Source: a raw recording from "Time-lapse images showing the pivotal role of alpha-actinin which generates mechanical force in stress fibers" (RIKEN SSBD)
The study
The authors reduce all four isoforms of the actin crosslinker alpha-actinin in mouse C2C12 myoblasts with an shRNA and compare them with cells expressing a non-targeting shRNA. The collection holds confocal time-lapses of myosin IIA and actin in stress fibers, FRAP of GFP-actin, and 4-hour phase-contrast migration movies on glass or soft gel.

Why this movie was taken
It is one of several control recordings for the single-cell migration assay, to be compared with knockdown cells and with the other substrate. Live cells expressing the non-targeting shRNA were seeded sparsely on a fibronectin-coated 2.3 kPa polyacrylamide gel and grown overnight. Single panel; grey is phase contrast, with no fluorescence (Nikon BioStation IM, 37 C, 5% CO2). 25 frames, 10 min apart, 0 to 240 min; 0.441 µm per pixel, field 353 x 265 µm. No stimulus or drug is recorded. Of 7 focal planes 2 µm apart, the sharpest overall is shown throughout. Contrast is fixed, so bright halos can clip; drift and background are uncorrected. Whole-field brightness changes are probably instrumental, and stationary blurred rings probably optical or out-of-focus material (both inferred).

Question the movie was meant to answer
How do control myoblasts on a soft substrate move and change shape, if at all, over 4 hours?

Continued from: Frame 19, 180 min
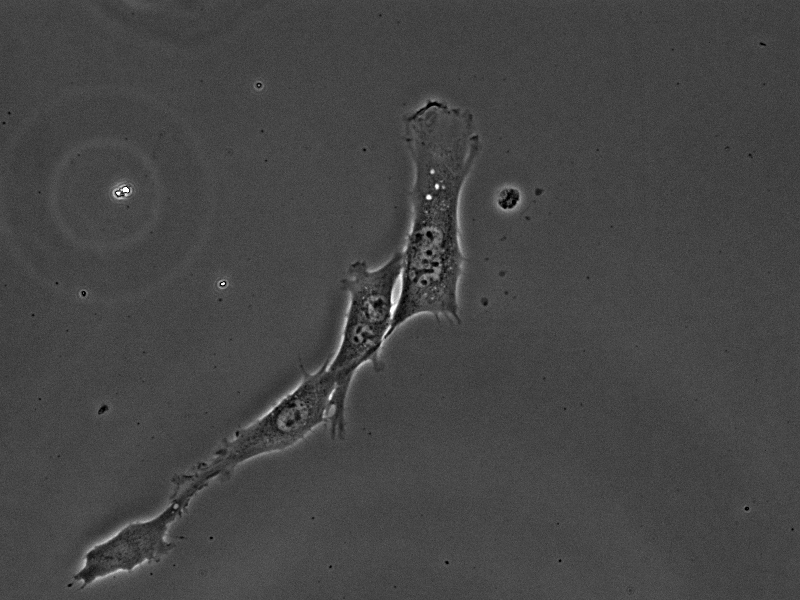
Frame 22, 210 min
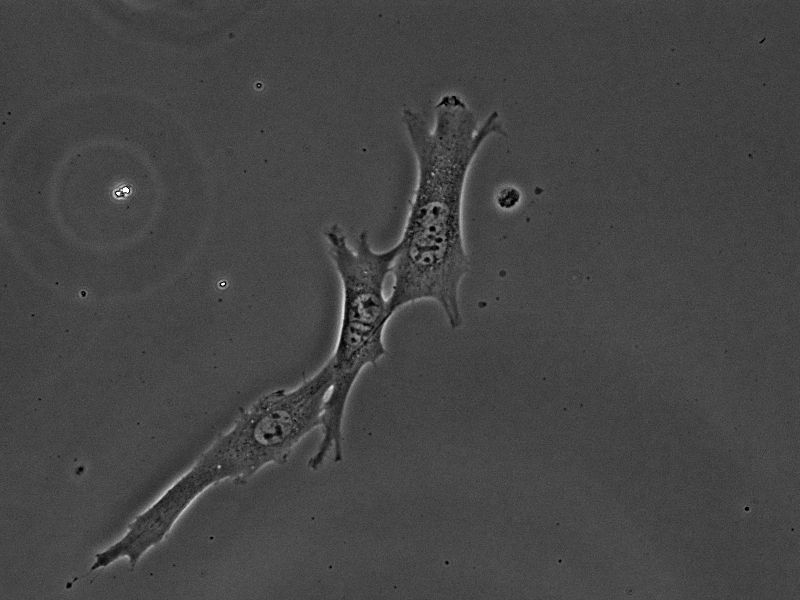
The tail cell has apparently joined with the anucleate end. Their narrow contact widened by 190 min and became a smooth, unbroken process with no visible seam, which favours continuous cytoplasm over touching, though phase contrast cannot exclude overlap. A bright vesicle travelled about 25 µm from the contact toward the tail's nucleus; because it was already at the contact at 180 min, its journey shows inward transport but does not test whether material crossed. The far tip then pulled in about 12 µm, leaving specks and a probable retraction fibre, as the tail's nucleus slowed.

The body cell's lamella split into prongs between deepening notches. Its central tip advanced until 200 min, then fell back into dark ruffles, probably because adhesion was patchy. Its nucleus still advanced about 10 µm, and its bright vesicles faded, consistent with macropinosome processing.

The middle domain extended 15–20 µm at both ends, yet its paired nuclei barely moved, so opposing protrusions produced little migration. The straight dark strand from the body cell's rear across the middle cell was bold at 190–200 min and thinner by 210 min, as a shrinking bridge or overlapping process might be; abscission stays unresolved.

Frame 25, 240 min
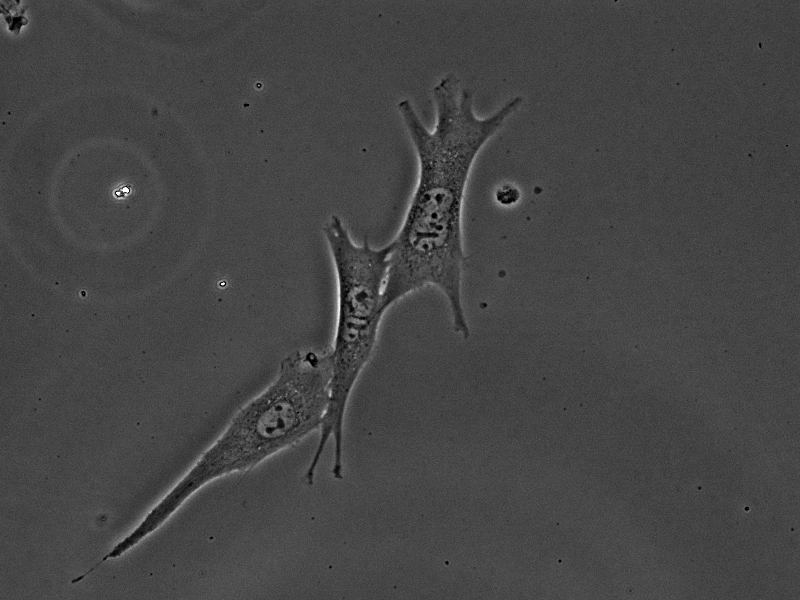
The tail cell has reversed polarity and is turning back toward its siblings. Its nucleus paused until 220 min, then moved about 5 µm back, toward a new ruffle beside the middle cell; that ruffle's dark ring could be a forming macropinocytic cup. The far process thinned to roughly half its width, lost its spikes and left a retraction fibre. Cytoplasm is probably withdrawing into the cell body, which strengthens the case for fusion with the anucleate end.

The body cell's central lamella surged about 23 µm by 220 min, then lost about 14 µm, again probably through weak adhesion. Side prongs held while its nucleus crept forward 5–6 µm. That nucleus now looks like one large, smooth oval rather than lobed, and longer than the tail's, fitting unequal chromosome shares.

The middle cell smoothed its flank and lengthened its rear prongs, but its paired nuclei barely moved. Chains of bright slits now mark both borders, favouring abutting cells, though abscission remains unresolved.

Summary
The myoblast crawled by pushing out an actin-driven front, gripping fibronectin, and probably using myosin to pull its body forward. From 0 to 20 min its front advanced faster than its nucleus. By 50 min the front had slipped back while the nucleus caught up. The nucleoli dispersed at 70 min, and by 80–100 min the body had rounded and released its front, as in mitosis, while the long tail and its widened end stayed attached. The body became two-lobed at 110 min, with two dark masses inside, a third dark bar at the tail base, and blebs there. From 120 min it flattened in separate domains; nuclear outlines began to show at 140 min and were clear by 160 min. Three nucleated domains resulted, the middle one apparently with two nuclei, so division was probably abnormal. The body cell then crawled away along a broad lamella, which later split into prongs. The tail cell moved the opposite way, apparently joined a nucleus-free end whose tether had probably snapped by 150 min, and turned back by 240 min. The middle cell stretched without travelling far. Abscission was never resolved.

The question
Partly. This control myoblast moved slowly and changed shape strongly. Before mitosis its nucleus advanced about 13 µm in 50 min (0–50 min), or 0.27 µm/min, with the front extending and slipping; a non-dividing cell in another control movie kept a similar pace (about 56 µm in 200 min). It then stopped crawling to divide (70–120 min), so a single four-hour track would mix migration with mitosis. Afterwards (150–240 min) the body and tail nuclei each ended roughly 30 µm away in opposite directions, while the middle nuclei drifted only about 6 µm after 180 min. The gel therefore supported spreading and polarity, but tip adhesions probably often failed. One probably abnormal lineage cannot represent the control population, and without a knockdown or glass comparison it says nothing about alpha-actinin.

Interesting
1. Three nucleated domains arose from one mother with unequal nuclei (160–240 min). Multipolar segregation, perhaps in a polyploid mother, could explain this. Before mitosis the mother's nucleus covered roughly 410 µm², against about 200–335 µm² in most control nuclei sampled by eye from three other movies; G2 growth could account for part of that. In confined cancer cells, divisions into three or more daughters occur, and daughters sometimes fuse again [PMC3382600]. Three domains are fairly certain; the mechanism is not. Live histone and centrosome labels would show spindle poles, and a membrane label or photoactivated cytoplasmic GFP would test whether the domains remain joined.

2. The tail's widened end stayed spread through mitosis, probably separated by 150 min, when the tail process ended in a bulb across an empty gap, and apparently joined the tail cell after a thread reached it at 170 min. It may be a motile, nucleus-free fragment. The lack of a visible nucleus is fairly convincing, the separation probable, the fusion less sure. A DNA dye, a membrane label and cytoplasmic photobleaching across the contact would test them.

3. The tail base blebbed and thickened at 110 min, then became a daughter's territory. Cytoplasm, and perhaps chromosomes, may be squeezed into an attached tail, so the mother's shape could guide where daughters spread. Swiss 3T3 fibroblasts in fibrin gel also keep long attached protrusions while their bodies round, and divide in line with them [cited in PMC4872764]. This is tentative here. Myosin and histone imaging, low-dose blebbistatin, or laser cutting of the tail could test it.

